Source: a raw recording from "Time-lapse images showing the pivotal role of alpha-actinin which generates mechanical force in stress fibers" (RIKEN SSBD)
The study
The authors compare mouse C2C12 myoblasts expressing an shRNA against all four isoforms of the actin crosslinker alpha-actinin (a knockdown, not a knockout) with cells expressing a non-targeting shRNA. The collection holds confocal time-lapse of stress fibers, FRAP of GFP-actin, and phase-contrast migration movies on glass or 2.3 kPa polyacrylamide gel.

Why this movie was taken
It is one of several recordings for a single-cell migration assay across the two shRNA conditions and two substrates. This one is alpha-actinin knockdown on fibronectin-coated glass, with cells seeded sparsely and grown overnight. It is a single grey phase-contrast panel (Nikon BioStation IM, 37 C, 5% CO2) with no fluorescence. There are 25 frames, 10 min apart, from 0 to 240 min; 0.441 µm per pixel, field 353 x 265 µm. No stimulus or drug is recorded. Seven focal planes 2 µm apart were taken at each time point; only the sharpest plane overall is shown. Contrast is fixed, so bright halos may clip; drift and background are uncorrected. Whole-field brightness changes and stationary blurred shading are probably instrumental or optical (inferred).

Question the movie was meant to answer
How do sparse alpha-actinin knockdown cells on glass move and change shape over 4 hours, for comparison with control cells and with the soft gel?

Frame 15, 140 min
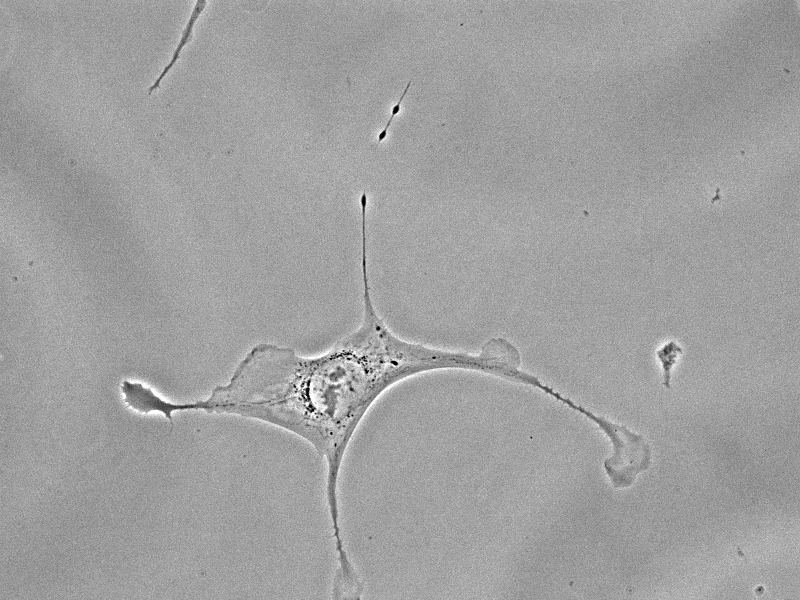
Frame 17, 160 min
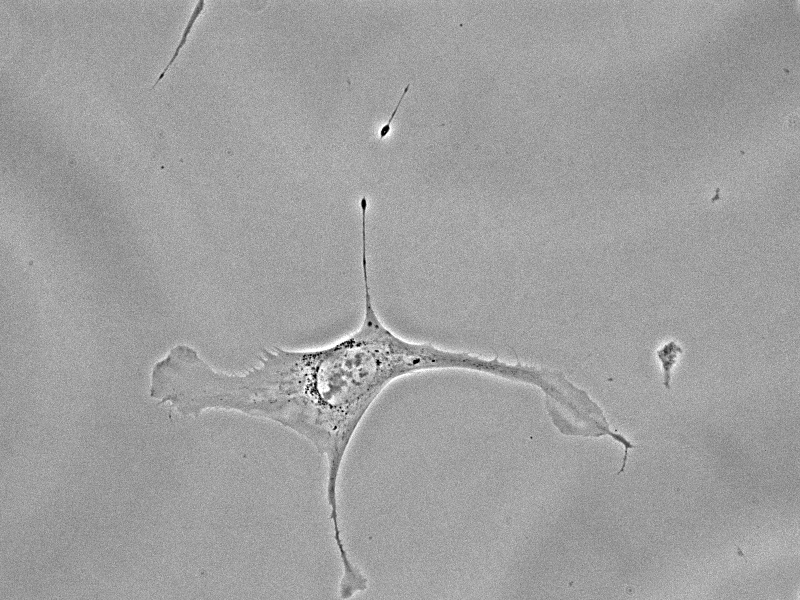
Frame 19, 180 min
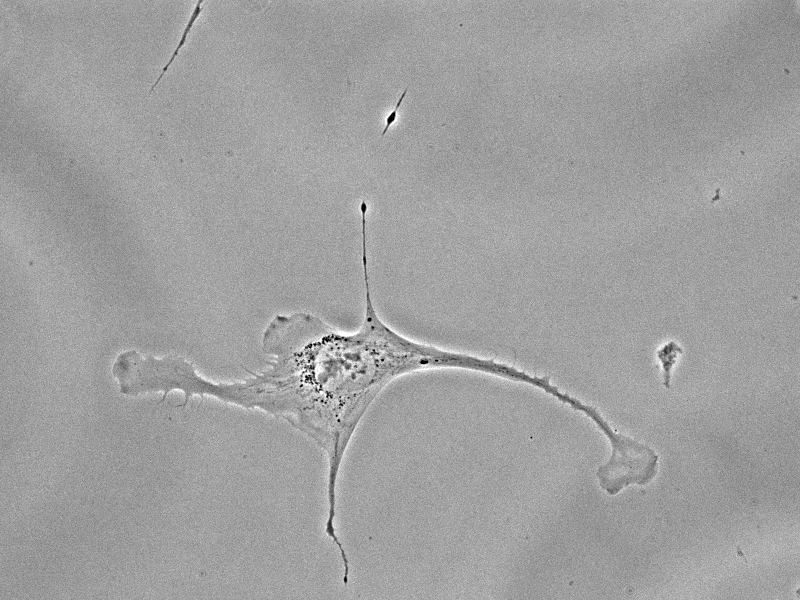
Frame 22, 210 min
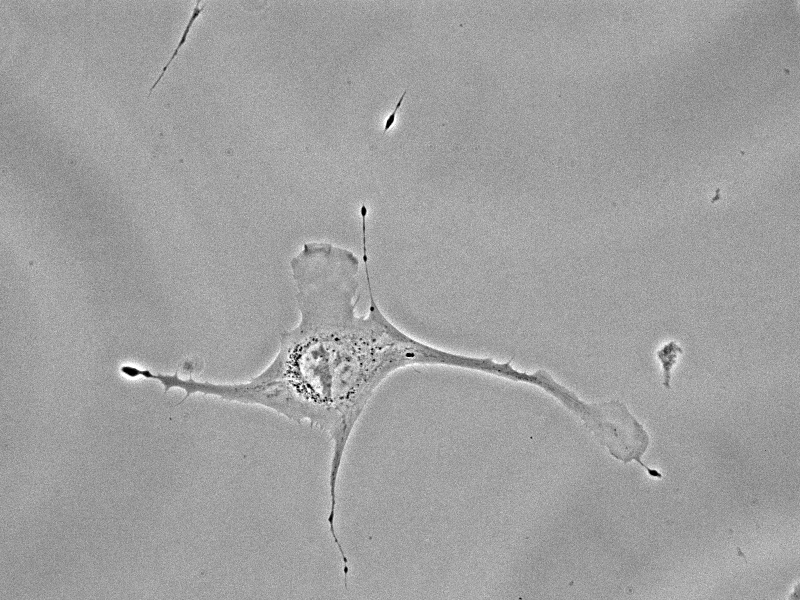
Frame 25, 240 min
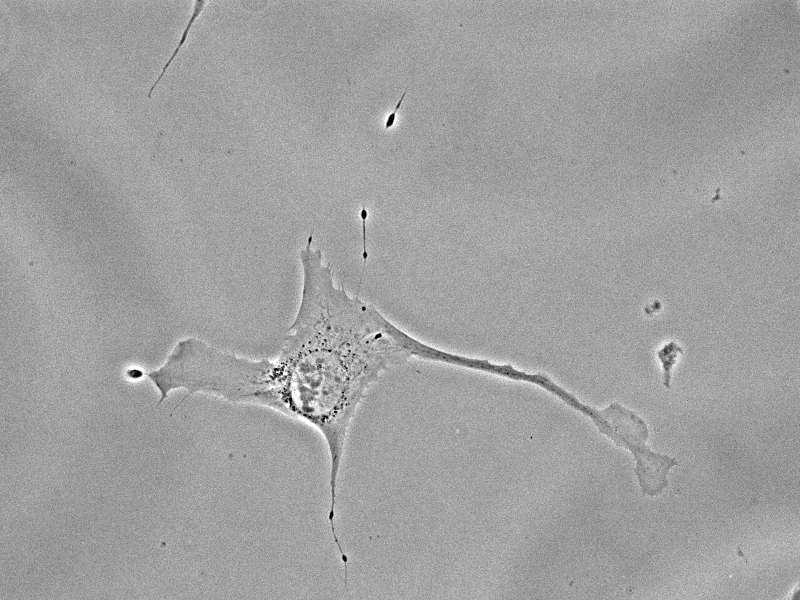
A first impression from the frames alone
The fourth arm may be a wave sent the wrong way, leaving the opposite arm without a refill. Seen: the 170 min bud appears 40 min after the previous one at nearly the same edge, but it grows alongside the tail as a fourth arm instead of along the opposite arm. The opposite arm gets no new sheet and its tip rounds into a club by 210 min. The next sheet, at 230 min, enters the opposite arm as the fourth arm retracts. The forward arm, whose sheets start on its own shaft, keeps cycling. Inference: alternating routing from a shared launch site explains this pattern, including the unaffected forward arm, without cell-wide competition for membrane tension. It also suggests how a travelling wave could create a branch. The nucleus had moved close behind this edge, which might bias the direction. This is a single switch.

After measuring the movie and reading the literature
New cell arm, and two old arms quiet
A muscle precursor cell with reduced alpha-actinin sent one of five sheets from its shoulder into a new arm instead of its left arm, but a second arm fed from elsewhere went quiet at the same time, so re-routing alone is not supported and chance cannot be excluded.

Tests that would decide this are missing: no background rate of fan loss, few births, and no readout of Rac, actin or tension. What follows is what the pixels show in two cells.

In this alpha-actinin knockdown myoblast, five sheets leave the upper left shoulder in four hours. Four enter the left arm; one, budding at 170 min, becomes a fourth arm. That bud lies 13-16 um nearer the old tail than the earlier ones. The next sheet, at 230 min, goes left again. Drift, repeated frames and projection are not the cause: this is one focal plane, though 10 min sampling could hide brief sheets.

The first reader inferred that one shared site was routed to the new arm, starving only the left arm. Two measurements count against it, and one partly for it.

Collapse of the left tip is not a sign of starvation: the tip rounds into a dark club in all three earlier, refilled cycles, 20-30 min after the bud, and 40 min after it in the unfed one. In favour of routing, the unfed club alone fails to recover for four frames.

The bottom arm, whose sheets arise on its own shaft, was overlooked. Its widest part is 11.5-18.8 um in all 18 frames to 170 min and 7.3-9.2 um in all 7 from 180 min. This meets one of the reader's own conditions for refutation once, not "routinely". The right arm is spared, as the reader said.

A second knockdown cell (_10) had two births. At the second, the neighbouring arm became a stick by eye within 10 min and fanned again from 210 min while the new arm remained broad. After the first, two arms narrowed, but only 30-60 min later, and one had been thin before. Overall, 3 of 3 births in two cells were followed by loss of another arm's fan and 3 of 3 left an active arm untouched. Because fans collapse often anyway, chance (about 40%) is as likely as a partial cell-level coordination (about 40%); routing as main cause is about 12%. Cause is untested. Two controls show no comparable switch, but their shapes differ and they were only viewed on alternate frames, so nothing links this to the knockdown.

The nearest paper I opened in passages, PMC13538037, shows soma-launched waves in neurons entering one process while others retract and regrow. PMC5741660 shows tips retracting to meet an incoming wave. Only a possible myoblast example that forms a new arm is left as new. The primary source paper was not available; the authors' review does not describe this in the passages read.

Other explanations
1. Independent events, about 40%. Arms gain and lose fans at random and the bottom arm was becoming a tail. For: one switch only; 3 of 3 earlier left-tip cycles also collapse; _10's bottom arm was thin before. Against: bottom arm loss within one frame of the new arm (main), and neighbour collapse within one frame of the second birth (_10). Neither coincidence was tested against a background rate.

2. Routing from one shared site as the main cause (first reader), about 12%. For: one sheet at a time at the shoulder, no left refill for 60 min, club not recovering until after 230, right arm unaffected. Against: bottom arm silenced too, clubs also form with refill, bud displaced 13-16 um. It is not excluded if the bottom arm's loss was unrelated, and it may explain the left arm's slow recovery within any of these readings.

3. The broken tail frees that edge, about 8%. The thread broke by 130 min (opening movie sheets), 40 min before the bud; temporal relation only.

4. Nuclear position sets direction: weak, as the nucleus is also close at 230.

5. Image artefact: excluded for the main shape changes. The movie is one focal plane of seven, not a projection or average, so overlap cannot create an arm. The 10 min interval could hide a brief sheet or a short club, and the 4 h excerpt cuts off the fourth arm's fate.

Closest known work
Nearest, opened in passages: PMC13538037, cortical neurons. Same: Arp2/3 waves from the soma enter one process while others retract; a Rac-induced soma lamellipodium makes neighbouring neurites retract, then regrow after it leaves. Differs: neurons, about 2.6 waves per hour, labelled actin, many cells. What is left as new: a possible myoblast counterpart in which the sheet makes a new arm, seen in 2 cells without molecular readout.

PMC5741660 (opened in passages): waves run from neurite base to tip and the growth cone retracts 15-20 um to merge with the wave. Same: tip retraction before refill, which makes the club ordinary. Differs: neurons, no change of route.

PMC3914813 (opened in passages): model of transient and travelling lamellipodia as excitable actin. Same: sheets moving along an edge. Differs: no arms competing in the passages read.

PMC5372798, PMC4805541, PMC6168249: abstracts only in search output, not opened; neuronal waves, and actin blobs stalling where dendrites branch.

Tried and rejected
- First segmentation left holes in thin sheets; replaced. It includes halo, misses part of the fourth arm at 210, and areas are relative.
- Areas were not used to score clubs because halos inflate them; minimum grey in the left-tip box detects the clubs seen by eye at 60, 100 and 150.
- Fixed boxes for the left and right arms, and in _10, are weak where maxima sit at box edges or adjacent structures enter; bottom-arm loss and the _10 collapse were checked by eye.
- Nucleus bias: not supported by the 230 launch.
- Starvation as cause of the left club: not supported (3 of 3 refilled cycles also club).
- Not done: background rate of fan loss, scoring of KD _5, measurement of controls.
- Other movies were viewed on alternate frames; _10 was viewed whole and measured, _5 also cropped.
- Searches for fibroblast branching and competing protrusions found no direct match.

